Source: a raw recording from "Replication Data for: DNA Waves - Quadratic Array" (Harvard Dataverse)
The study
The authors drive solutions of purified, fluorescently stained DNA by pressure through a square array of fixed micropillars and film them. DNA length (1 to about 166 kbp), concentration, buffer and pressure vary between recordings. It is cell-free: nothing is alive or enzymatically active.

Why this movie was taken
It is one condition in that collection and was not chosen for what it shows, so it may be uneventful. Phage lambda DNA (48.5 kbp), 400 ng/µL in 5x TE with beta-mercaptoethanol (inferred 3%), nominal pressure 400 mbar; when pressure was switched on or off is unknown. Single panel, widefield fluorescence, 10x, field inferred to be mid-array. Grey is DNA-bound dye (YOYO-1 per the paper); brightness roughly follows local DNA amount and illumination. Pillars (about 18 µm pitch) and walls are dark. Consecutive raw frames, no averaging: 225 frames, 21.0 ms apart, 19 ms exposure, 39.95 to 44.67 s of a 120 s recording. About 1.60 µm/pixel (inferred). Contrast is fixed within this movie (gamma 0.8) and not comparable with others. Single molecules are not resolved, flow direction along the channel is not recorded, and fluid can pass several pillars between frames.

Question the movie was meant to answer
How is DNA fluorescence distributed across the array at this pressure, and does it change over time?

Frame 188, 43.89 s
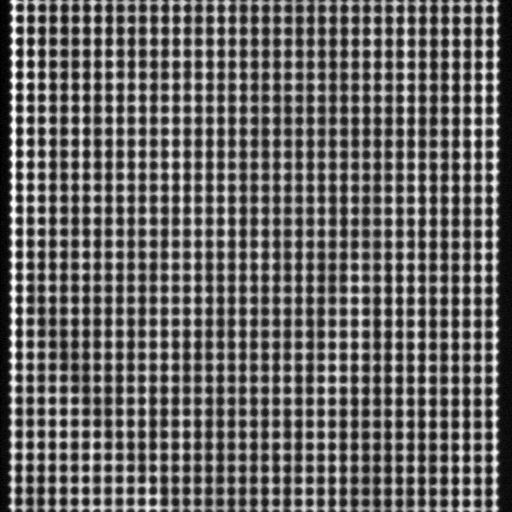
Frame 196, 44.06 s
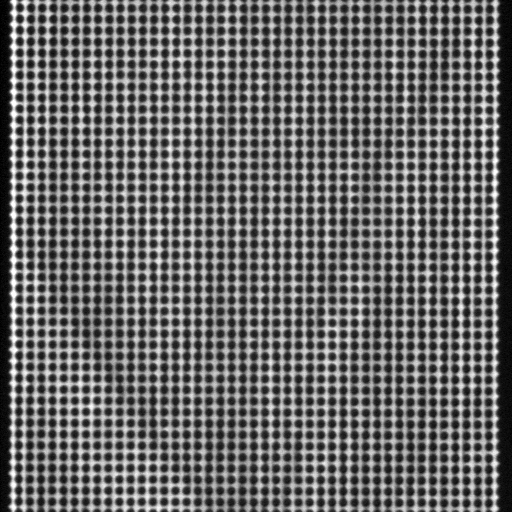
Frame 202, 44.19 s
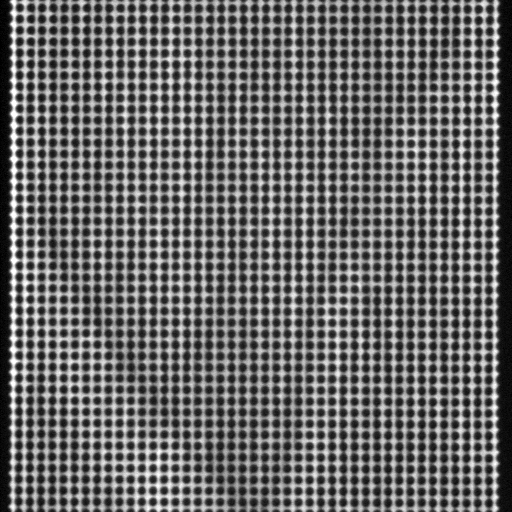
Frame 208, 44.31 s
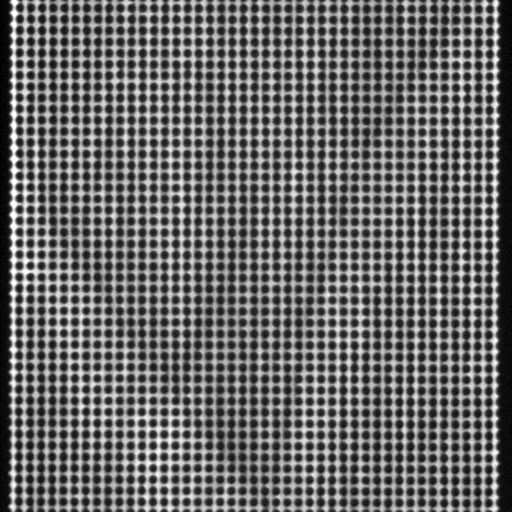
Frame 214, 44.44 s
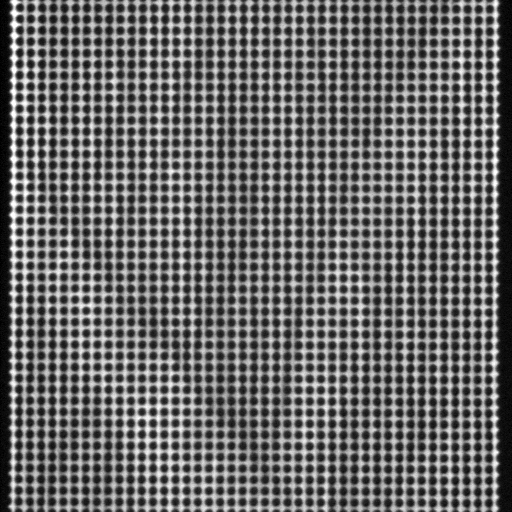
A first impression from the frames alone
Two oblique DNA-poor fronts of opposite slant join into one travelling, strengthening V. Seen: a slanted poor strip with a rich trailing flank near the brighter wall and a mirrored one on the far side enter separately. By about 44.2-44.3 s they advance together at about 2-3 pillars per 0.13 s, and contrast near the apex keeps growing to the last frame. Known: oblique DNA waves of two mirrored orientations are described for circular-pillar arrays [PMC10603618], so oblique waves alone are not new. Inference: the arms become phase-coupled across about 40 lanes at a low pressure where most of the movie is only weakly patterned. This may show how a single front grows into a crossing pattern. A V-shaped concentration parcel arriving from upstream is not excluded.

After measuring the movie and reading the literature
Two slanted DNA wave fronts meet and cross
When a DNA solution is pushed through a grid of tiny pillars, two slanted bands of uneven DNA concentration come together into a V that travels several times more slowly than the fine DNA texture beside it; this looks like one corner of the diamond wave pattern already described in this system, and one filmed meeting cannot show whether the bands influence each other.

First, what cannot be shown: coupling between the two fronts needs many events with arrival times. This movie holds two crossings, one strengthening and one fading, so the first reader's phase-coupling is untested.

A solution of phage lambda DNA is pushed through a dense square array of round pillars. The reader saw two oblique DNA-poor fronts join into a strengthening V. The fronts are real. They score about twice the quiet-frame level; the same detector finds nothing comparable at 300 or 25 mbar and strong fronts of both slants at 2000 mbar. They appear in undivided frames, and their growth survives a different reference. The frames are raw and consecutive, so no averaging or projection made them, but the clip ends while contrast is still rising.

The description needs correcting. The arms are not mirror images: in the lower half the left leans about three times as much as the right and moves sideways several times faster. The lower right arm appears to be a slowly drifting border seen since about frame 110, after an earlier front passed. The lines meet inside the field only at about 44.4 s.

Do the arms affect each other? The evidence is mixed. For: the apex slows from about 8.5 to 5.2 px/frame and the left arm's slope changes near the meeting, although the earlier value is extrapolated below the frame and the fit window changed. Against: lateral speeds show no abrupt change, the crossing at frame 225 is no brighter than the summed flanks, and the earlier crossing faded. At 2000 mbar strong waves of the two slants tend to alternate instead of coinciding.

A parcel carried from upstream is unlikely. Texture beside the fronts moves at about 20-25 px/frame and the left front at about 5-7. It is inferred, not seen, that the texture marks the fluid.

The best reading is ordinary: members of the known pair of mirrored elastic waves meet where they intersect, weakly and intermittently excited at 400 mbar. The 300 mbar clip starts at time zero, so its quietness may reflect timing as well as pressure.

The source paper (doi:10.1039/D2LC01051H) could not be read. The same group's later papers report two mirrored wave types with equal probability for circular pillars (PMC10603618) and a repetitive diamond pattern in the quadratic array (PMC10893274). A V is one corner of such a diamond. What remains is a single meeting near onset with a possible change of slope, worth a check in the full 120 s recording.

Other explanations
1. Arms interact or become phase-coupled (the reader's inference), about 14%. Needs many events with arrival times; cannot be run on two. For: left slope and apex speed change around meeting; both arms strengthen in the same 0.7 s. Against: joining strengthened in only 1 of 2 events; crossing brightness is below the sum of the two flanks at frame 225 (0.275 against 0.32-0.37); lateral speeds differ several-fold. Slant-energy correlation is 0.12 in this movie, inside the circular-shift null (-0.26 to 0.66), so no evidence either way. At 2000 mbar it is -0.38, below the null (-0.20 to 0.18): strong left and right waves tend to alternate there, which itself could be an interaction, of the opposite sign to locking.

2. V-shaped parcel carried from upstream, about 3%. For: inlet not filmed. Against: front is 3-5 times slower than the texture beside it. Upstream seeding of a wave is not excluded.

3. Artefact of optics, display, normalisation or excerpting, about 2%. Against: raw consecutive frames, no projection or averaging; fixed contrast; pattern visible in undivided frames and with a different reference; absent through the same detector at 300 and 25 mbar. The excerpt does end while contrast is still rising, so 'strengthening to the last frame' is partly where the clip was cut.

4. Wake of a defect or clog, about 1%. For: slow lower right border. Against: it drifts about 65 px, and both slants occur at 2000 mbar.

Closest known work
PMC10893274 (opened): nearest. Same DNA, concentration, buffer and quadratic array type. Reports a repetitive diamond pattern of waves of different orientations at high flow, about 50 rows of start-up, kymographs (Fig. 2) and fluctuations that grow with flow rate; suggests that persistent time-averaged patterns could come from interfering waves. Captions suggest Figs 1-2 and Movie S1 show the waves; not viewed. Left as new: one isolated V in the weak regime and a front-to-texture speed ratio, neither found in the passages read.

PMC10603618 (opened): two mirrored wave types for circular pillars, one type for triangular pillars, threshold flow for waves. Differs: triangular pillars, 36 um pitch.

PMC9611613 (opened): concentration instabilities of DNA streams in displacement arrays; no crossing fronts in the passages read.

D2LC01051H (source): not available, not opened.

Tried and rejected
- My first claim that apex speed is unchanged at meeting: withdrawn after a check.
- General claim of additive crossing: withdrawn. It rests on frames 219-225 of one event. At 2000 mbar the test gave n = 8 sampled frames, crossing 0.43 against sum 0.46, below the sum in half of them: consistent with additivity but too few to claim.
- Short-lag 2D texture correlation: peak stuck at 2-4 px, residual fixed pattern. Replaced by row-to-row delays, where some long separations gave spurious negative lags and the left lanes at frames 150-225 locked onto the front; speed uses the consistent short separations.
- Texture speed at 2000 mbar (40 px/frame): not used, waves dominate.
- Slant-energy correlation: underpowered in the main movie.
- 50 mbar movie: different sparse device.
- A check failed on a missing module; a check returned no output.

